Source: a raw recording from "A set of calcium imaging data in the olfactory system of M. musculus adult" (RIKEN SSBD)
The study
The collection uses in vivo two-photon GCaMP imaging at several stages of the olfactory pathway to compare activity during nasal airflow (natural breathing, artificial sniffing or continuous flow) and during odors at several dilutions.

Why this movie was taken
It is one trial of a series with valeraldehyde or benzaldehyde under periodic or continuous airflow. The signal is thought to come from mitral/tufted cell dendrites in glomeruli of the olfactory bulb (inferred; GCaMP variant not recorded). From the file label, the odor is valeraldehyde 1:100 with periodic airflow, one artificial sniff per 0.6 s. Both panels show the same 509 x 24 µm strip, 0.66 µm per pixel. Top, gray: fluorescence, lightly smoothed. Bottom: dF/F against the 47-52 s mean, blurred by 4 µm: black no change, red +30%, yellow +80%, white +150% or more, blue -25%, cyan -50%. There are 207 frames, 0.106 s apart, each the mean of 3 scans (about 5-6 frames per sniff), covering 47.0-68.8 s of a 76 s recording. Odor onset near 54 s is inferred from other trials and unconfirmed here. There is no stimulus or breathing trace, no motion or bleaching correction, and the detector offset is not subtracted. The recording was not chosen for its content and may be uneventful.

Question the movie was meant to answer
Does fluorescence in this strip change with the periodic airflow or around the presumed odor time, and if so where, when and in which direction?

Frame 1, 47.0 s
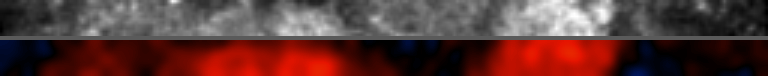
The strip probably crosses several glomeruli of the olfactory bulb, the neuropil balls where axons of sensory neurons sharing one odorant receptor release glutamate onto the apical dendrites of mitral and tufted cells. Spikes and synaptic input let calcium into these dendrites and GCaMP brightens; periglomerular and short-axon cells restrain the response. Known work shows that airflow alone can drive this pathway: sensory neurons differ in mechanosensitivity, and airflow excites the sensory axons of roughly half of glomeruli [reviewed in PMC13116878], so each sniff can impose a rhythm before any odor arrives. The trial asks how valeraldehyde adds to, reshapes or suppresses that rhythm when air is drawn every 0.6 s.

Odor is presumably still about 7 s away, yet the tissue is not uniformly at rest. Two patches, each roughly 80-100 µm wide and so about the size of a large mouse glomerulus, sit on average some 20-25% above their own 47-52 s mean. Neuropil beside the first is about 10% up, and a comparably textured region between the two is near its mean, which argues for glomerulus-specific activity over a shift of the whole field. One frame cannot tell whether this is a sniff-locked peak or the tail of earlier, slower activity.

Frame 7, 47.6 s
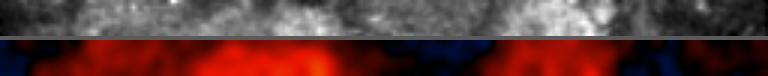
The two glomeruli went through one full cycle of activity in about 0.6 s, matching the artificial sniff, so the elevation at 47.0 s now looks like a sniff-locked peak and not a slow tail. Dendritic calcium fell together in both, from about 20-25% above their mean to roughly 25% below it at 47.4 s, then was back at the mean within 0.1 s and raised again about 20-25% at 47.6 s. Neuropil beside the first glomerulus followed at about two thirds of that size, while the textured region between them barely changed, suggesting that airflow drive differs between glomeruli. Before the presumed odor, the likely source is mechanosensitive sensory input, with calcium clearance and perhaps periglomerular inhibition shaping the fall.

A thin process beyond the second glomerulus did the opposite, brightening about 15-20% at 47.3-47.4 s as the glomeruli dimmed. It could be an antiphase dendrite, but a small movement of tissue through focus could also reveal it. One cycle cannot establish the rhythm.

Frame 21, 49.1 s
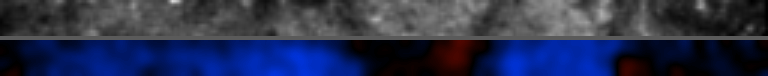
The airflow rhythm now holds over several cycles. Calcium in the two glomeruli's dendrites peaks again at 48.2-48.3 and 48.8-48.9 s, 0.6 s apart, and dips between, with both glomeruli about 15% below their mean and still falling at 49.1 s. This supports repeated drive by each artificial sniff, probably through mechanosensitive sensory axons, before the presumed odor. The two rise and fall together because they share the airflow, and neuropil beside the first joins them more weakly, reaching about 13% above and 16% below its mean.

The cycles are nearly uniform. Peaks reach about 20-25% and troughs about -20 to -25% in both glomeruli, so each sniff delivers a similar drive and the dendrites neither adapt nor build up over these two seconds. Swings this smooth, spread over a 0.6 s cycle, can be followed by a fast GCaMP and need no tissue movement to explain them.

The glomerulus-sized region between them changes by only about 7% or less, dipping at the first peak but not the second, which gives no steady sign of lateral inhibition. The thin process stays within about 10% of its mean and does not repeat its earlier brightening at the troughs at 48.0 and 48.6 s.

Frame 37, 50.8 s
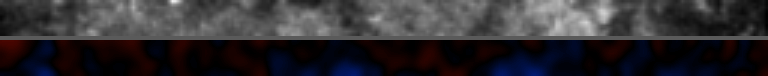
The airflow rhythm continues before the presumed odor, with the two glomeruli's dendrites rising together to about 20-25% above their mean at 49.4 and 50.1 s and about 15-20% at 50.6-50.7 s, one sniff period apart. Between these rises calcium falls to about -20 to -25%. Because the mean includes the peaks, the troughs probably mark recovery between sniffs and need not reflect active inhibition. In companion trials of this same strip under continuous airflow, the glomeruli lack this 0.6 s rhythm before odor, so the airflow pulses cause it.

The coupling is not rigid. At 50.5 s the first glomerulus is still about 15% low, while the second is only about 5% low, and the second also leads on the rise at 49.3 s. This favors separate sensory input or local inhibition in each glomerulus over one shared movement.

The region between them rises about 5-8% near the first two peaks and dips slightly in the troughs, a weak, slightly late copy of its neighbors. The thin process brightens by less than 10% at 50.4-50.5 s and barely changes otherwise.

By 50.8 s both glomeruli are near their mean, falling from the peak at 50.6-50.7 s.

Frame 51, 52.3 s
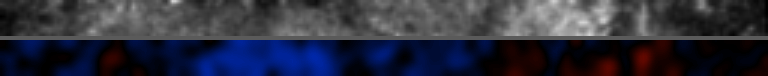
The two glomeruli's dendrites keep following the artificial sniffs before the presumed odor, rising together about 17-25% above their mean at 51.2 and 51.9 s, with troughs of about -20 to -25% at 51.0, 51.6 and 52.2 s. The timing gives one calcium cycle per sniff, and the first glomerulus's peaks and troughs are as large as in earlier cycles. Neuropil beside the first glomerulus swings with them as before, at a little over half their size, so it probably shares the airflow input.

On all three rises the second glomerulus is ahead, at 51.1, 51.7 and 52.3 s; at 52.3 s it is back at its mean while the first is still about 12% low. The first also lagged at 50.5 s, so it probably receives its sensory drive a few tens of milliseconds later or clears inhibition more slowly.

The region between them rose slightly with its neighbors at 51.8 s and dipped with them at 51.6 and 52.2 s, weakening the case for opposing lateral inhibition. The thin process brightens about 5-10% both at the 51.0 s trough and at 52.2-52.3 s; movement through focus could contribute.

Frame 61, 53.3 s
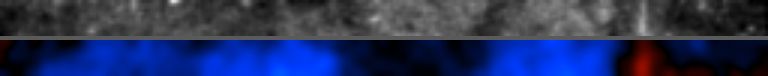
The two glomeruli's dendrites complete two more calcium cycles, rising together to about 25% above their mean at 52.4 and 53.0 s. Between and after these peaks they fall to roughly -20 to -25% at 52.8 and 53.3 s. The spacing gives one cycle per artificial sniff, and nothing yet separates an odor response from this airflow rhythm. The first glomerulus, behind at 52.3 s, catches up by the peak, then lags again on the next rise: at 52.9 s the second is already about 15% up while the first is only at its mean. The short delay therefore recurs on the rise and fades by the peak, as expected if the first is driven slightly later in each sniff.

Neuropil beside the first glomerulus follows at about half their size. The region between the two moves less than about 10%, but roughly in phase with them, further weakening the case for lateral inhibition there.

The thin process is brightest, about 15% up, at the 53.3 s trough, but it is also raised through the 52.4 s peak, so it does not simply alternate with the glomeruli. A small focus shift may reveal it, yet the weak response of the comparably textured middle region shows that calcium, and not movement, dominates the glomerular swing.

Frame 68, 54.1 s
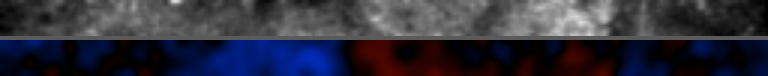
The two glomeruli's dendrites complete another airflow cycle, with no clear odor response yet near the presumed onset. Calcium peaks about 20% above the mean at 53.6-53.7 s, one sniff after the previous peak, and falls to about -20 to -25% at 54.0 s.

The second glomerulus recovers first after both troughs. At 53.5 s it is already rising while the first stays near -20%, and at 54.1 s it is back at its mean while the first is still about 12% low. This repeats the small delay seen on earlier rises, and it disappears by the peak. Neuropil beside the first glomerulus also recovers earlier, so the delay is local, probably reflecting later sensory drive or stronger early inhibition and not a uniform focus shift.

The region between them is about 5-8% low as its neighbors rise at 53.5-53.6 s, then about 4% up during their fall at 53.9-54.1 s. These are the size of its earlier fluctuations, so they give no evidence of an early odor effect.

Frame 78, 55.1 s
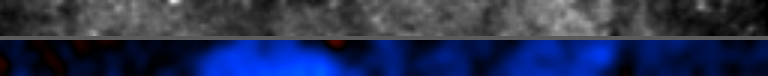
The shared airflow rhythm breaks up just after the presumed odor onset, the first plausible odor effect here. At 54.2-54.3 s both glomeruli and the neuropil beside the first still rise together, the glomeruli to about 20% and the flank to about 10%. At 54.6 s the first glomerulus, which had been the last to recover on each sniff, is already about 13% up while the second is near -20%: its drive now comes about 0.1 s ahead of the others. Calcium in the second then surges to nearly 40% at 54.8 s, with its brightest parts near 55%, and the flanking neuropil reaches almost 50% at 54.9 s, both above their earlier peaks, while the first is already below its mean and reaches about -20% at 55.1 s.

Valeraldehyde probably adds sensory drive to the second and flanking areas and shifts or cuts short the first, as odors are known to set glomerulus-specific latencies within a sniff [PMC8059884]. The flanking neuropil, about 100 µm wide and sharply bounded during its surge, now looks like a glomerulus in its own right, not a weaker follower.

Its surge collapses to the mean within 0.2 s, so the input was brief. The area of the thin process beyond the second glomerulus turns dim after 54.9 s, unlike its flicker before. One altered cycle cannot confirm odor.

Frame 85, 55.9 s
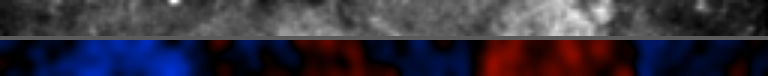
Valeraldehyde now probably drives the second glomerulus sniff by sniff. Calcium in its dendrites jumps from about 5% below the mean at 55.3 s to 35% above at 55.4 s and 45% at 55.5 s, one airflow period after the 54.8 s surge and about twice the usual pre-odor peak. Its trough at 55.8 s is only about -6%, where earlier troughs reached -25%, so its whole activity is lifted. It is climbing again by 55.9 s.

The first glomerulus nearly misses a beat: it rises only to just below its mean at 55.4 s, then sinks to about -30% at 55.8 s before returning to the mean. That could reflect presynaptic or lateral inhibition, or weaker airflow drive. The flanking neuropil's 54.9 s surge does not recur; it falls to about -20%, so it gives a burst at onset and not a sustained odor response. The area of the thin process beyond the second glomerulus also stays about 10% low.

A process crossing the second glomerulus, possibly an apical dendrite, is already the brightest part at the 55.5 s peak and stands about 15% above its surroundings at 55.6-55.7 s as they dim, so it responds more strongly and keeps calcium slightly longer.

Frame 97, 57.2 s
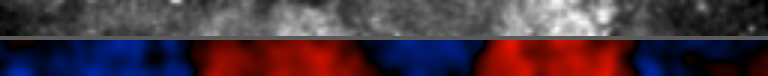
The probable valeraldehyde response is now a repeating pattern in which the two glomeruli no longer peak together. Dendritic calcium in the second reaches about 40% above its mean at 56.1 s and 35% at 56.7 s, one sniff apart, and its troughs stay at only about -5 to -10%. The first now leads by about 0.1 s: it peaks at about 7% at 56.0 s, 10% at 56.5 s and 16% at 57.2 s while the second is still climbing, but is already below its mean when the second peaks, then sinks to nearly -30%. Its peaks are smaller than before odor but grow from sniff to sniff, so its activity is shifted earlier and cut short, either by inhibition or by differently timed sensory input, and partly recovers.

The flanking neuropil stays below its mean, between about -5 and -22%, so its sniff-driven swing is roughly halved and its floor lowered. Adaptation or inhibition could contribute; the abrupt start argues against bleaching. The area of the thin process beyond the second glomerulus remains 5-15% low, another structure held down.

The process crossing the second glomerulus again outshines its surroundings, by about 20% at 56.2 s and 17% at 56.8 s. The unequal timing of the two glomeruli cannot come from one shared movement.

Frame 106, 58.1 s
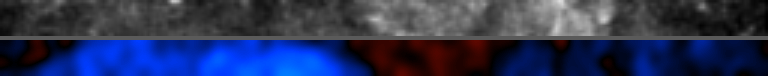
Sniff-locked input continues, but the second glomerulus's probable valeraldehyde response appears to be weakening. Calcium in its dendrites reaches about 35% above the mean at 57.3 s, then about 25% on the next cycle at 57.9 s, down from 45% earlier, and its troughs deepen to about -13%. Both the extra peak and the raised floor are therefore fading. Sensory adaptation or presynaptic inhibition could explain this.

The first glomerulus keeps its early, brief activity: it rises about 15% at 57.2 and 57.8 s, just before the second peaks, but is about 10-15% below its mean by 57.4 and 58.0 s while the second is still elevated. The flanking neuropil stays below its mean throughout, still cycling weakly between about -6 and -23%.

The process crossing the second glomerulus reaches about 40-45% at 57.3-57.4 s, outlasts its surroundings at 57.5 s and fades by 57.6 s; it rises less, about 30%, in the next, weaker cycle. Its size follows the glomerular response, which suggests an active dendrite and not a structure revealed by movement. The middle region brightens about 10% as the first glomerulus falls at 58.0 s, which could be delayed activity or motion.

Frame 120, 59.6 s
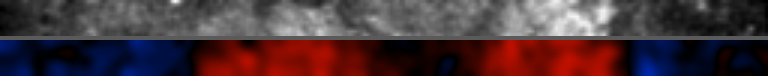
The sniff-locked rhythm continues, and the two glomeruli still keep different timing, so the probable odor effect has not clearly ended. The first glomerulus's dendrites rise to about 13% at 58.3 s and 17% at 59.0 s, each time about 0.1-0.2 s before the second reaches its peak of about 23% at 58.5 and 59.1 s. By 58.6 s the first has dropped to about -20% while the second is still about 5% up, and at 59.4 s the first is near -27% and the second near -17%. Both are raised about 15-20% at 59.6 s, the moment when the first's early peak overlaps the second's rise, so this need not mean that they have resynchronized.

The second glomerulus has settled to peaks of about 23%, about half its largest surge and close to its level before odor, which fits adaptation or inhibition balancing the odor drive.

The process crossing it is about 35% up at 58.5 s and still 14% up at 58.6 s as its surroundings fade, supporting an active dendrite with slower calcium decay. The middle region again brightens about 10% when the first falls at 59.4 s; delayed activity or motion remain possible. The flanking neuropil cycles weakly, always below its mean.

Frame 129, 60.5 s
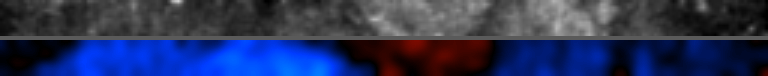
The strip now repeats nearly the same sequence on two successive sniffs, with the first glomerulus leading, so the probable odor-related timing persists. Both glomeruli's dendrites are about 15-20% above their mean at 59.6 and 60.2 s. Roughly 0.1 s later the first has fallen to or just below its mean while the second is at about 26%, then 20%. By 60.0 and 60.5 s the first has sunk to about -25% and the second to about -17% and -11%.

The first also rises first: at 60.1 s it is about 12% high while the second is at its mean. Before odor, the second led on every rise, by about 20 ms; now the first leads by about 60-90 ms, so their order has reversed. Earlier sensory drive to the first, followed by inhibition or an early end of that drive, could produce this.

The flanking neuropil peaks just below its mean, at about -5%, and falls to about -20% at both troughs, so the airflow still reaches it although its activity is held down. The middle region brightens about 10% at those troughs, from delayed activity or a small focus shift.

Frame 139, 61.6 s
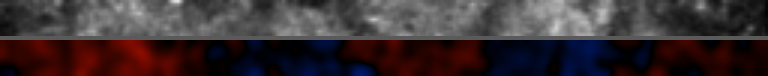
The probable valeraldehyde response gives way to a shared airflow rhythm within about two sniffs. The flanking neuropil, depressed since about 55 s, jumps to about 15-20% above its mean at 60.8-60.9 s and about 24% at 61.4-61.5 s, and is still about 10% high at 61.6 s. These peaks exceed the 9-16% it reached before odor, so it overshoots. This recovery argues against bleaching and favors release from inhibition or restored sensory drive as the odor clears.

The first glomerulus loses its lead by missing a beat, much as it did at onset. At 60.7 s its dendrites are near -30%, and on the next sniff they reach only about -2% at 60.9 s while the second glomerulus and flanking neuropil are already up; it is still near -20% at 61.3 s while they recover. By 61.4 s all three are raised together, about 17-23%. The second no longer outlasts the first.

The middle region stays about 10% up from 60.7 to 61.1 s, so its brightening is not confined to troughs. With no stimulus trace, odor offset is only inferred, but the change affects all three areas within one sniff.

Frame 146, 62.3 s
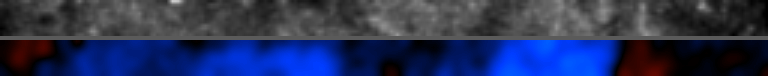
The first glomerulus now gives the strongest response, supporting its release from odor-linked suppression. Its dendrites fall to about -25% at 61.8 s, then jump to nearly 30% above their mean by 62.0 s, one sniff after the 61.4 s peak. That is its largest peak since odor presumably began, but only slightly above its 21-26% before odor, so its airflow drive is restored and does not clearly rebound. The second glomerulus reaches only about 12%, below its usual 15-25% before odor, reversing the ranking seen during its 35-45% peaks. Odor clearance could do this by restoring the first and leaving the second adapted or inhibited, while airflow still excites both.

The flanking neuropil reaches about 18% and is still 14% up at 62.1 s, above its pre-odor peaks, so its recovery persists. All three dim by 62.3 s.

The middle region brightens about 13% as the first falls at 61.7 s, but not at the 62.3 s trough, so this opposition is inconsistent. The thin process beyond the second glomerulus is visible again, about 8% up, at 62.2-62.3 s, now that its odor-time dimming has ended.

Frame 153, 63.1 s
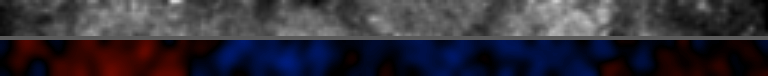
The first glomerulus again outresponds the second, so its recovery from probable odor-linked suppression now spans two sniffs at nearly the same strength. Its dendritic calcium reaches about 26% above the mean at 62.7 s, one airflow period after the 62.0 s peak, while the second reaches only about 8%. The flanking neuropil joins at about 19%. A repeat makes chance variation less likely and fits restored airflow drive to the first, with the second still adapted or inhibited.

The old recovery order also returns: at 62.5 s the flanking neuropil is at its mean and the second is rising through -13%, while the first remains near -19%. By 63.1 s the flanking neuropil again leads the next rise, while the two glomeruli are both about 5% below their mean.

The first falls from its peak to about -20% over about 0.3 s, the same course as in its sniff cycles before odor, so ordinary calcium decline between sniffs is enough to explain it.

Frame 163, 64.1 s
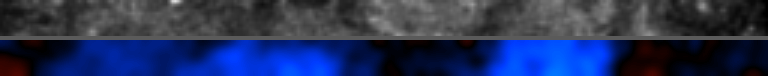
The first glomerulus outresponds the second for a third and fourth sniff, so the change in ranking is probably a lasting state after odor. Its dendritic calcium reaches about 26% above the mean at 63.2 s and 27% at 63.8 s, while the second reaches only about 10% each time. The flanking neuropil peaks with them at about 20%, still above its pre-odor level.

The timing is again that of the period before odor. At 63.4 and 63.9-64.0 s the second glomerulus is already lower than the first, whereas during the probable odor response it stayed high longest. Both still sink to about -20 to -25% near 63.6 s and 64.1 s, so airflow still paces the second, but its peaks are about half the 20% it averaged before odor. The shared rhythm has returned without the old balance of strengths: sensory adaptation or lingering inhibition probably restrains the second.

The middle region dips about 5% at both peaks but about 10% at 63.6 s, so it shows no strict opposition.

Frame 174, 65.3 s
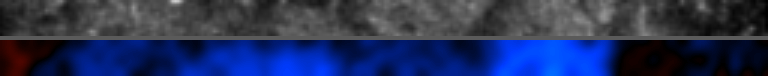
The post-odor state persists for a fifth and sixth sniff: airflow still drives all three glomerulus-sized areas, but the second glomerulus responds least. Dendritic calcium in the first reaches about 25% above its mean at 64.5 and 65.0 s, with the flanking neuropil near 20% both times, while the second reaches only about 10%. Its troughs remain near -25%, only slightly deeper than before odor, so mainly its sniff-evoked peak has shrunk. Lasting sensory adaptation or presynaptic inhibition fits that better than bleaching, which would not spare the first and flanking areas.

Timing is stable too. At 64.6 s the second is already slightly below its mean while the first is still about 5% high; at 64.9 s the flanking neuropil leads the recovery and the first lags.

The middle region rises slightly with the first of these peaks but not the second, and dips about 10% at 65.3 s with its neighbors, again arguing against steady opposition. The thin process changes by only a few percent.

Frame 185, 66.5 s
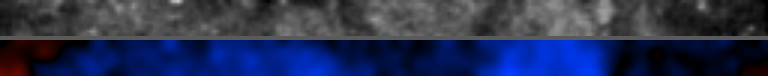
The post-odor state continues for a seventh and eighth sniff, with airflow still driving all three glomerulus-sized areas. Dendritic calcium in the first reaches about 26% above its mean at 65.6 s and 22% at 66.3 s, with the flanking neuropil near 16% both times. The second reaches about 16-17%, above its recent 8-12%, so its adaptation or inhibition may be easing, though a brief peak could fall between samples. A bright spot at its far margin, perhaps a juxtaglomerular cell or dendrite, rises slightly more, to about 20-25% at 66.3 s, so the response is not uniform.

Timing also repeats: at 66.0 s the flanking neuropil is back at its mean while the first lags near -15%. The second then falls with the first, to about -20% at 66.5 s, and is the lower of the two.

The middle region dips about 7% at 65.5 s, rises about 6% as its neighbors fall at 65.8 s, but is near its mean at the next peak. Delayed activity or a small focus shift could explain this inconsistency.

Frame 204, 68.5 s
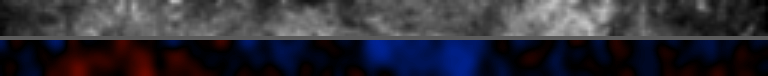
Airflow keeps driving the strip at full strength, one cycle per sniff. Dendritic calcium in the first glomerulus rises to about 25% above its mean at 66.8 and 67.4 s and about 20% at 68.0 s, with the flanking neuropil at about 13-16%, and between these peaks falls to about -20 to -25%. The sensory drive to the first has therefore neither adapted nor weakened over these sniffs.

The second glomerulus reaches about 15% at 66.8 s, which would support its adaptation or inhibition easing, but only about 10% on the next two sniffs, while its troughs still reach about -25 to -28% at 67.1, 67.7 and 68.4 s. Its recovery is therefore not established. It also keeps its early fall: at 67.5 s it is back near its mean while the first and flanking areas are still about 8% high, and at 68.2 s it is low while the first is only just at its mean.

The middle region is about 7-8% up at 67.4-67.5 s with its neighbors and about 10% low at 68.5 s when they are near their means, so it has no fixed relation to them.

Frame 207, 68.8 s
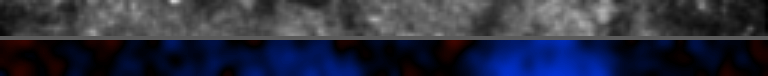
Airflow still drives the strip as the record ends. At 68.6 s dendritic calcium in the first glomerulus jumps from its mean to about 22% above it, with the flanking neuropil near 16% and the second glomerulus near 12%. The post-odor order also holds: by 68.7 s the second is back at its mean while the first and flanking neuropil are still about 10-13% high, and by 68.8 s the second is lowest, near -14% and falling. Its weak, brief response fits lingering adaptation or presynaptic inhibition.

The middle region is about 6% low at the peak and returns to its mean as its neighbors fall.

Overall, sniff-locked calcium precedes the presumed odor. From about 54.6 to 60.6 s valeraldehyde probably boosted the second glomerulus, advanced and shortened the first, and depressed the flanking neuropil after one surge, leaving the second weaker. A repeat trial of the same odor and airflow on this strip shows the same sequence in the same places, so chance is unlikely; without a stimulus trace, the exact odor times remain inferred.

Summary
Each artificial sniff probably excites sensory axons, which release glutamate onto mitral/tufted dendrites in glomeruli; calcium entry brightens GCaMP, while local interneurons limit the response. Before the presumed odor (47.0-54.4 s), two glomeruli rose together every 0.6 s, very regularly, to roughly 15-27% above their mean, and fell to about -20 to -26% between sniffs. The second led the first by about 20 ms. A third glomerulus-sized area beside the first followed at half to two thirds of that size, while the region between the two changed little. At 54.6 s the shared timing broke up. The second glomerulus surged to about 35-45% on several sniffs with a raised floor, then declined to about 20-25% from 57.9 s. The first began to peak about 0.1 s earlier and fall sooner, after nearly missing a beat at 55.4 s. The flanking area gave one surge of nearly 50% at 54.9 s and then stayed below its mean, as did a thin process beyond the second glomerulus. Around 60.7-61.4 s the flanking peaks returned, larger than before odor, and shared timing returned after the first skipped another beat. From 62.0 s the first responded as before odor and the second least, through 68.8 s. Valeraldehyde driving one glomerulus, with inhibition, adaptation or altered sensory input reshaping the others, is the probable explanation.

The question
Yes, largely answered. Fluorescence changes with the 0.6 s airflow period: the two glomeruli are high at 47.0 s and low at 53.3 s, and such cycles recur throughout, strongest in the three glomerulus-sized areas. Companion trials of the same strip under continuous airflow lack this rhythm before odor. Around the presumed odor time the direction differs by place: the second glomerulus increases (54.8, 55.5, 56.1 s), the flanking area decreases (about 55-60.6 s, after its surge), and the first is retimed, already about -25% at 58.1 s while the second is only about -5%. A repeat trial with the same odor and airflow shows the same changes, so chance is unlikely; the stimulus trace is still missing, so exact odor times are inferred. Small focus shifts are possible, but odor pulses under continuous airflow give equally steep falls, so fast falls do not require them. With 5-6 frames per sniff, individual peak heights are uncertain by a few percent.

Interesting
1. The order of the glomeruli reversed. The second led the first by about 20 ms before odor, the first led by about 60-100 ms from 56 to 60 s, and the old order was back by about 61.4 s; the repeat trial does the same. Under continuous airflow, valeraldehyde excites the first glomerulus at about 0.6 s intervals, so the odor is probably excitatory there and resets its timing instead of simply silencing it. High confidence in the reversal, low in its cause. Suppressed calcium in these cells usually mirrors reduced glutamate input, with little sign of lateral inhibition [PMC8059884]; test by imaging glutamate and calcium together, locked to a recorded sniff trace.

2. The second glomerulus stayed weak for at least six seconds after the probable response, with peaks near 12% against 20% before, while the first stayed strong; the repeat trial matches. Sensory-neuron adaptation is a good candidate, since a 30 s odor exposure weakens glomerular responses for minutes mainly through the periphery [PMC4585128], though presynaptic inhibition could also outlast the odor. High confidence in the weakness, low in its cause; test by imaging sensory axon terminals, blocking GABA-B receptors, and running no-odor trials.

3. A process crossing the second glomerulus responded more strongly than its surroundings and stayed bright as they faded (55.7, 56.2 and 57.4 s), by 15-20%, only around odor time and again in the repeat trial. It may be one apical dendrite with stronger or later input, or slower calcium clearance. Moderate confidence that it is activity and not motion; test with a calcium-insensitive reference fluorophore and sparse labeling.

